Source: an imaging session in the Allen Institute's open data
# A patch of mouse visual cortex follows where the eye points, even on a blank screen

A mouse sits still in front of a plain grey screen. Its eye swings about ten degrees backward, and a group of neurons in its primary visual cortex switches on and stays on for some twenty seconds. Nothing on the screen has changed. The same neurons favour the same direction of gaze during a film, during photographs and during flickering squares.

In this session, about one excitatory cell in eight followed gaze in this way. Their position in the cortex hints that they may be seeing something stationary that was no part of the experiment. Gaze also mattered to the rest of the population: a few degrees of eye rotation changed its response to a film, while half an hour of elapsed time did not. All measurements below come from one hour in one mouse.

## The circuit and the experiment

Primary visual cortex holds a map of the retina. Each neuron responds to a small region of the image, its receptive field, and that region moves through the world whenever the eye turns. Input from the thalamus arrives mainly in layer 4 and passes up to layers 2 and 3. There it is combined with signals from neighbouring parts of the map and with signals about movement and arousal.

The recording, from the Allen Institute's V1 Deep Dive, covered six planes between 242 and 322 µm deep. This is probably the bottom of layer 2/3 and the approach to layer 4. The mouse was a 101-day-old female whose excitatory neurons made the calcium indicator GCaMP6s. Each plane was imaged six times a second. About a third of the 2,019 cell outlines appeared to repeat a signal seen nearby, usually in another plane, which left 1,323 cells. Activity is the rise above a cell's quiet level, as a percentage of its typical brightness, after subtracting the glow of the surrounding axons and dendrites, called the neuropil.

The mouse was head-fixed, free to run, and had no task. It saw drifting gratings, either full-screen or in a 30° patch, along with sparse light and dark squares, photographs, eight showings of a two-minute film, and five minutes of grey.

The basic visual responses were ordinary. The film drove 79% of cells repeatably. Gratings produced tuned responses in 42%, and the population identified which of twelve directions a full-screen grating moved on 92% of trials. The squares revealed receptive fields in 15% of cells, more often for dark squares (132 cells) than for light ones (75).

The mouse ran 38% of the time, in bouts lasting minutes. Its eye made 219 quick jumps, or saccades, typically of 7°, about eight times a minute during running and once a minute at rest. In long rests the eye crept forward at roughly 4° a minute and then jumped back. Horizontal gaze stayed within a 14° range nine-tenths of the time. These angles are uncertain by about 30%, because they are calibrated by how far the receptive fields moved on the screen. "Forward" means toward the nose, assuming the usual placement of the screen.

## One cell in eight follows the direction of gaze

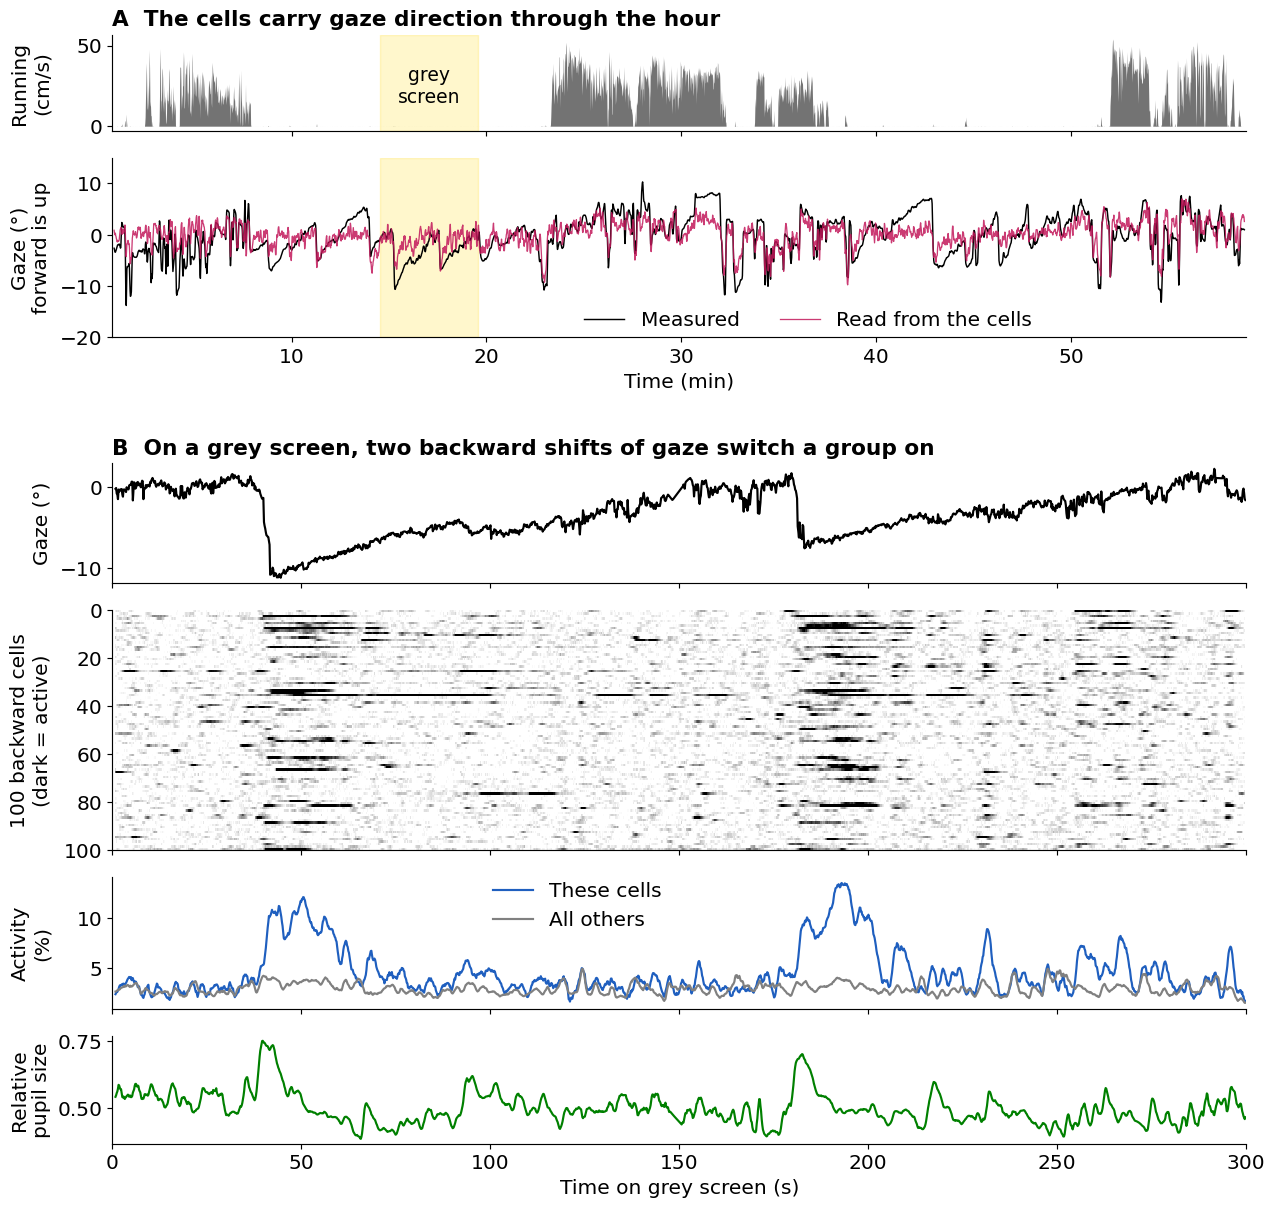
In 165 cells (12%), horizontal gaze predicted at least 2% of the variance in activity beyond what stimulus, running, pupil size and saccade timing predicted. The fraction was nearer 9% if saccades were allowed direction-specific aftereffects lasting several seconds. With the eye record shifted in time, about one cell passed. Of the 165, 129 preferred backward gaze and 36 preferred forward gaze. The share explained was usually modest, with a median of 4%, but reached 27%. Averaged over all cells, gaze accounted for 0.8% of variance, close to the 1.0% for running and arousal and well below the 9% for the stimuli. Smaller, roughly vertical movements of the eye predicted further activity in about 9% of cells.

The preference carried over from one stimulus to another. The 100 strongest backward cells, chosen without reference to the grey period, rose on grey from 3.6% at central gaze to 8.5% when the eye was more than 6° back. Chosen in the same independent way, such cells rose from 3.6% to 12.2% during the film and from 4.1% to 9.8% during the squares. The effect was weakest during gratings, from 2.8% to 4.6%. The grey period contained only two large shifts of gaze, both partly vertical, so that result leans on its agreement with the others. A third backward shift, before the stimuli began, raised the backward cells by a similar amount.

The population as a whole gave away where the eye was pointing. A readout trained on four kinds of stimulus followed gaze during the fifth, with an overall correlation of 0.71. Behavioural measures such as running and pupil size managed only 0.32.

The cells cared about where the eye landed. Across 66 backward saccades, the backward cells' activity correlated with how far back the eye ended up (0.57) and hardly at all with the size of the jump (0.09). Yet they made a poor gauge of position over long periods. On grey they faded after about twenty seconds, while the eye was still displaced, and the population missed much of the slow forward creep.

Arousal does not explain the backward group. Its activity more than doubled with backward gaze both during running and at rest. In the still mouse, 33 pupil dilations without a shift of gaze left it unchanged (−0.1 ± 0.3 percentage points). Twelve somewhat larger dilations with a backward shift raised it by 2.8 ± 0.7 points. The forward group is less secure, since its preference was clear mainly during running.

Movement of the brain is also an unlikely cause. A change of focus would tend to brighten a cell in one plane and dim it in the next, but 80 of 85 views of gaze cells in adjacent planes agreed in sign. The neuropil did brighten with backward gaze. The backward cells kept their preference after it was subtracted, however, and the forward cells moved against it.

## The gaze cells gather at depth and on one side of the map

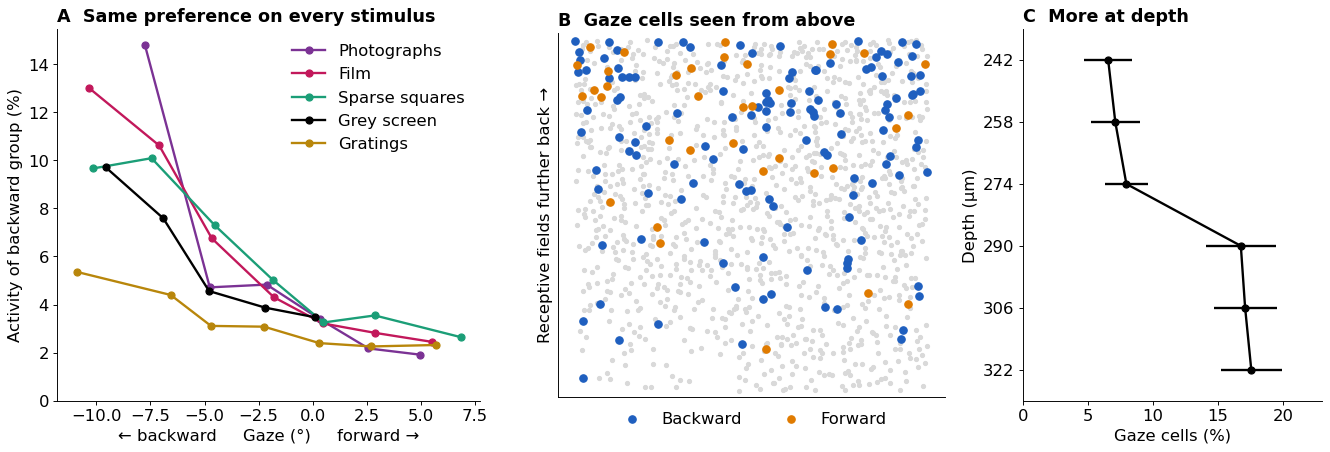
Gaze cells made up 7% of the three upper planes and 17% of the three lower ones. They were even more unevenly spread across the cortical surface. From one side of the imaged field to the other, their share fell by quarters from 22% to 12%, 7% and 5%. Both trends survived allowance for how bright and how active the cells were. They were also less often tuned to gratings than other cells, 28% against 44%.

The gradient across the surface ran along the axis that maps horizontal position in the visual field, covering about 23°. The gaze cells gathered where receptive fields lay furthest back, and most of them became active when the eye carried those fields further back still.

Two mechanisms could produce such cells. The first is an internal signal about the eye, or about a posture that accompanies it. Eye position is known to scale visual responses in primates. In mice, saccades drive visual cortex even with both retinas silenced, through the pulvinar nucleus of the thalamus (Miura and Scanziani, 2022). That signal is tied to the direction of the movement, however, whereas the activity here depended on the landing point and lasted many seconds.

The second mechanism is ordinary vision of something that never moves, such as an edge of the apparatus or a reflection. Turning the eye would bring it into the receptive fields of one part of the map, whatever the screen showed. This would explain the clustering, the gradual fading as cells adapt, and perhaps the enrichment toward the layer that receives thalamic input. There is also a faint hint of a reflecting surface. Sixteen cells responded to squares at one edge of the screen, about 50° from their neighbours' receptive fields, although only five did so in both blocks of squares and few were gaze cells.

The visual explanation is my best guess, and some evidence goes against it. The main cluster of receptive fields lay well inside the screen. A single fixed edge should also make a cell's preferred gaze vary with its place along the horizontal map, and it did not (correlation 0.07). Tracking the eye in complete darkness would separate the two accounts. Under either one, part of what would be called spontaneous activity in this circuit is tied to the position of the eye.

## A few degrees of gaze rewrite the response to a film

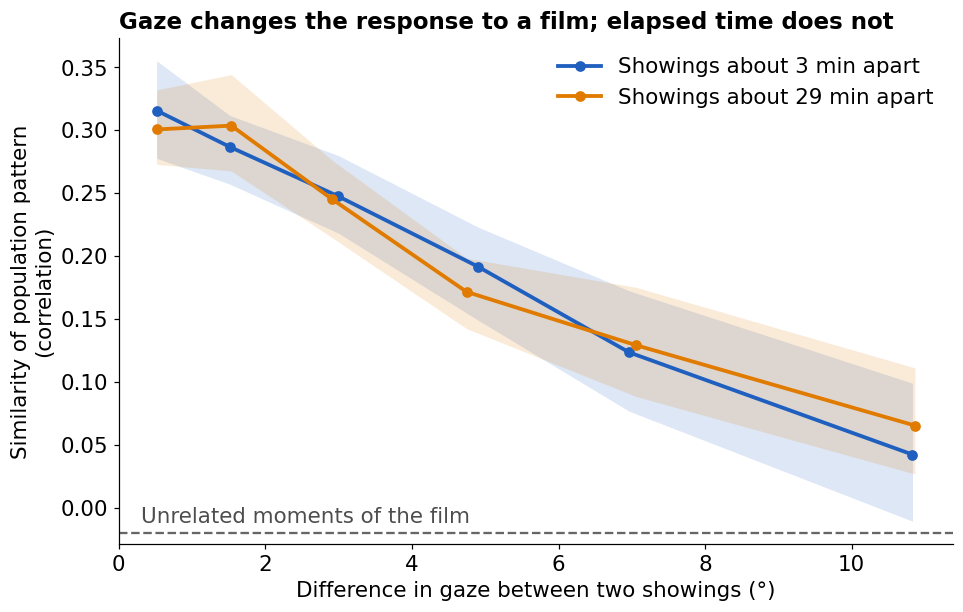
The mouse ran through most of the film, so the same scene can be compared across showings in the same behavioural state. When gaze matched to within 1°, the population's patterns for the same second of film correlated at 0.31. With gaze 4–6° apart the correlation was 0.18, and beyond 8° it was 0.06, not far above the level for unrelated scenes. A shift of about 6° therefore removed half of the repeatable pattern.

Similarity fell with gaze difference in all 25 pairs of showings that had enough running to compare, and the decline remained after allowing for pupil size and speed. It was not the work of the gaze cells. Without them the correlation still fell from 0.31 to 0.07.

Elapsed time had no detectable effect. With gaze matched to within 2°, showings about 3 minutes apart correlated at 0.30, and showings about 29 minutes apart also correlated at 0.30. State did matter. A running showing and a still showing correlated at only 0.13 despite matched gaze. There were too few still showings to tell whether rest brings a different pattern or just a noisier one.

The likely mechanism for the gaze effect is simple. Receptive fields are fixed to the retina, so a turned eye hands each cell a different piece of the scene. Mouse vision is coarse, but 6° is still about one stripe's width in the finer gratings that drove these cells. Responses to films are known to drift over weeks (Marks and Goard, 2021), and changes in behaviour can contribute to apparent drift (Sadeh and Clopath, 2022). Over half an hour, with running and gaze held alike, this circuit's response was stable.

## Large gratings lose their hold on the deeper cells

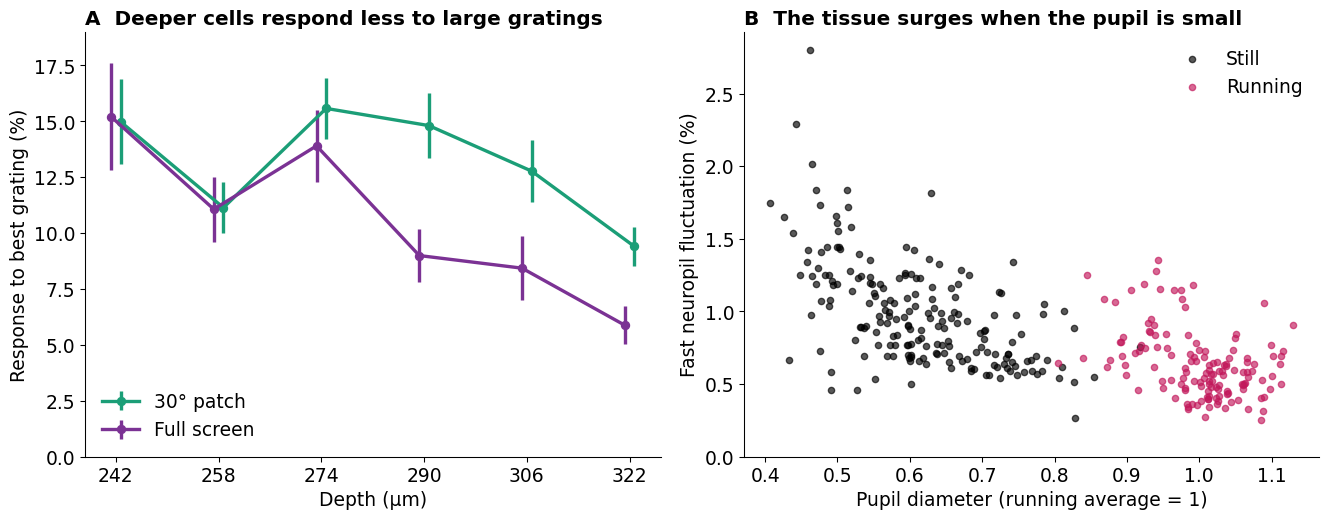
On average, a small grating drove this population far better than one that filled the screen. Pooled over all directions, the patch raised the activity of 30% of cells and the full screen only 5%. The mean response was three to five times larger for the patch, depending on how much neuropil was subtracted. Among the 558 tuned cells, 48% responded at least twice as strongly to their best patch as to their best full-screen grating, and 23% did the reverse.

The balance changed within only 80 µm of depth (panel A). In the upper three planes, the average response to a cell's best full-screen grating was 95% of the response to its best patch. In the lower three it was 63%, with a 95% confidence interval of 53–74%. The share of cells tuned to full-screen gratings fell from 29% to 18%, though the share tuned to patches also fell, from 37% to 29%.

Poorer imaging at depth is unlikely to be the whole cause. The comparison of sizes is made within the same cells, and the share responding to the film fell only from 82% to 77%. The difference also remained when the gaze cells were left out. It was carried mainly by strongly responding cells, though, and the trend was marginal when every tuned cell counted equally (p = 0.06).

The weakening of responses by large stimuli is called surround suppression. In upper layers it is known to depend partly on somatostatin-containing inhibitory neurons, which pool activity from a wide area (Adesnik and colleagues, 2012). That account gives no reason to expect more suppression toward layer 4. One guess is that the deeper cells inherit strong surrounds from their thalamic input. Another is that the upper cells have larger or more scattered receptive fields, which the patch covered less well. Two stimulus sizes cannot decide between these.

## Running may raise the gain, and deep rest brings surges

Tuned responses were about a quarter larger on running trials than on still trials of the same block, by 24% for full-screen gratings and 28% for patches. Each figure is uncertain by roughly 20–40 points. Running was also bunched toward one end of each block, and the gain for patches became unclear once elapsed time and gaze were allowed for. Earlier work found that running weakens surround suppression (Ayaz and colleagues, 2013), which predicts a larger benefit for the full screen. These estimates, from separate blocks, are too loose to test that.

Rest was not a single state (panel B). As the pupil shrank to about half its running diameter, the neuropil began to brighten in abrupt surges. Its fluctuations between 0.5 and 2.5 cycles per second averaged 1.2% with the smallest pupils and 0.6% during running. Different stimuli accounted for part of that gap, and under the same stimulus the ratio was about 1.5. Across 194 ten-second stretches without running, smaller pupils went with larger fluctuations (rank correlation −0.58). The relation had the same sign under every stimulus.

The five grey minutes held 27 large surges, often in clusters. About 11% of cells were consistently recruited, but subtracting the neuropil can also remove shared firing, and lighter subtraction gave 20–40%. Either way, a cell's response to one half of the surges barely predicted its response to the other half (correlation 0.1–0.2). The surges look more like a broad wash of input than the repeated firing of a fixed group.

Pupil size is known to track the activity of noradrenaline and acetylcholine fibres in the cortex (Reimer and colleagues, 2016). The surges probably appear as those inputs subside and the network slips into synchronous firing. The imaging was too slow to identify the underlying rhythm, and it cannot establish whether the mouse was drowsy.

## Similarly tuned cells vary together and keep little trace of the last grating

On the grey screen, the two largest patterns shared among cell bodies each held about 3.5% of the variance, against 1.2% by chance. One followed gaze (correlation 0.58). The other followed the neuropil (0.79), and grew to 5–11% with lighter subtraction.

During gratings, trial-to-trial fluctuations were shared according to tuning. The average pair of tuned cells, excluding immediate neighbours, correlated at only 0.01. Pairs preferring the same direction correlated at 0.06, pairs preferring opposite directions at 0.02, and pairs preferring perpendicular directions not at all. Lighter neuropil subtraction added up to 0.04 to each value without changing the order. This fits the known tendency of similarly tuned neurons to connect to one another. A common change in gain, acting on cells driven by the same stimulus, would give a similar result.

The preceding grating left little mark. Responses appeared 15–23% smaller after a grating of similar direction than after a roughly perpendicular one, but lingering calcium from the earlier response inflates the starting level in that comparison. With the carry-over allowed for, the response in the second half of a grating was the same in both cases, a ratio of 1.00 ± 0.08 (95% interval). Any direction-specific adaptation left by two seconds of motion was therefore small or had worn off about two seconds later. A briefer effect remains possible, since inferred firing in the first second was about 13% lower.

## A small group comes alive after the stimuli end

In the last minute of the recording the pupil opened to 1.4 and then 1.7 times its running diameter, which suggests that the screen had gone dark. The neuropil dimmed by about 9% and most cells fell quiet. One to two dozen cells did the opposite. For the final half minute the top 24 typically held 34% activity, against their usual 3%, and at least half averaged a level they had reached in less than 1% of the preceding hour. Only four of them were tuned to gratings, and only one was a gaze cell.

They may be cells that signal darkness, or cells that ordinary visual input holds under inhibition. This happened once, with no record of the screen, of running or, by then, of the eye, so it is only a lead. It does suggest, as the gaze cells do, that some neurons which ignore gratings respond strongly to conditions that the experiment never set out to test.

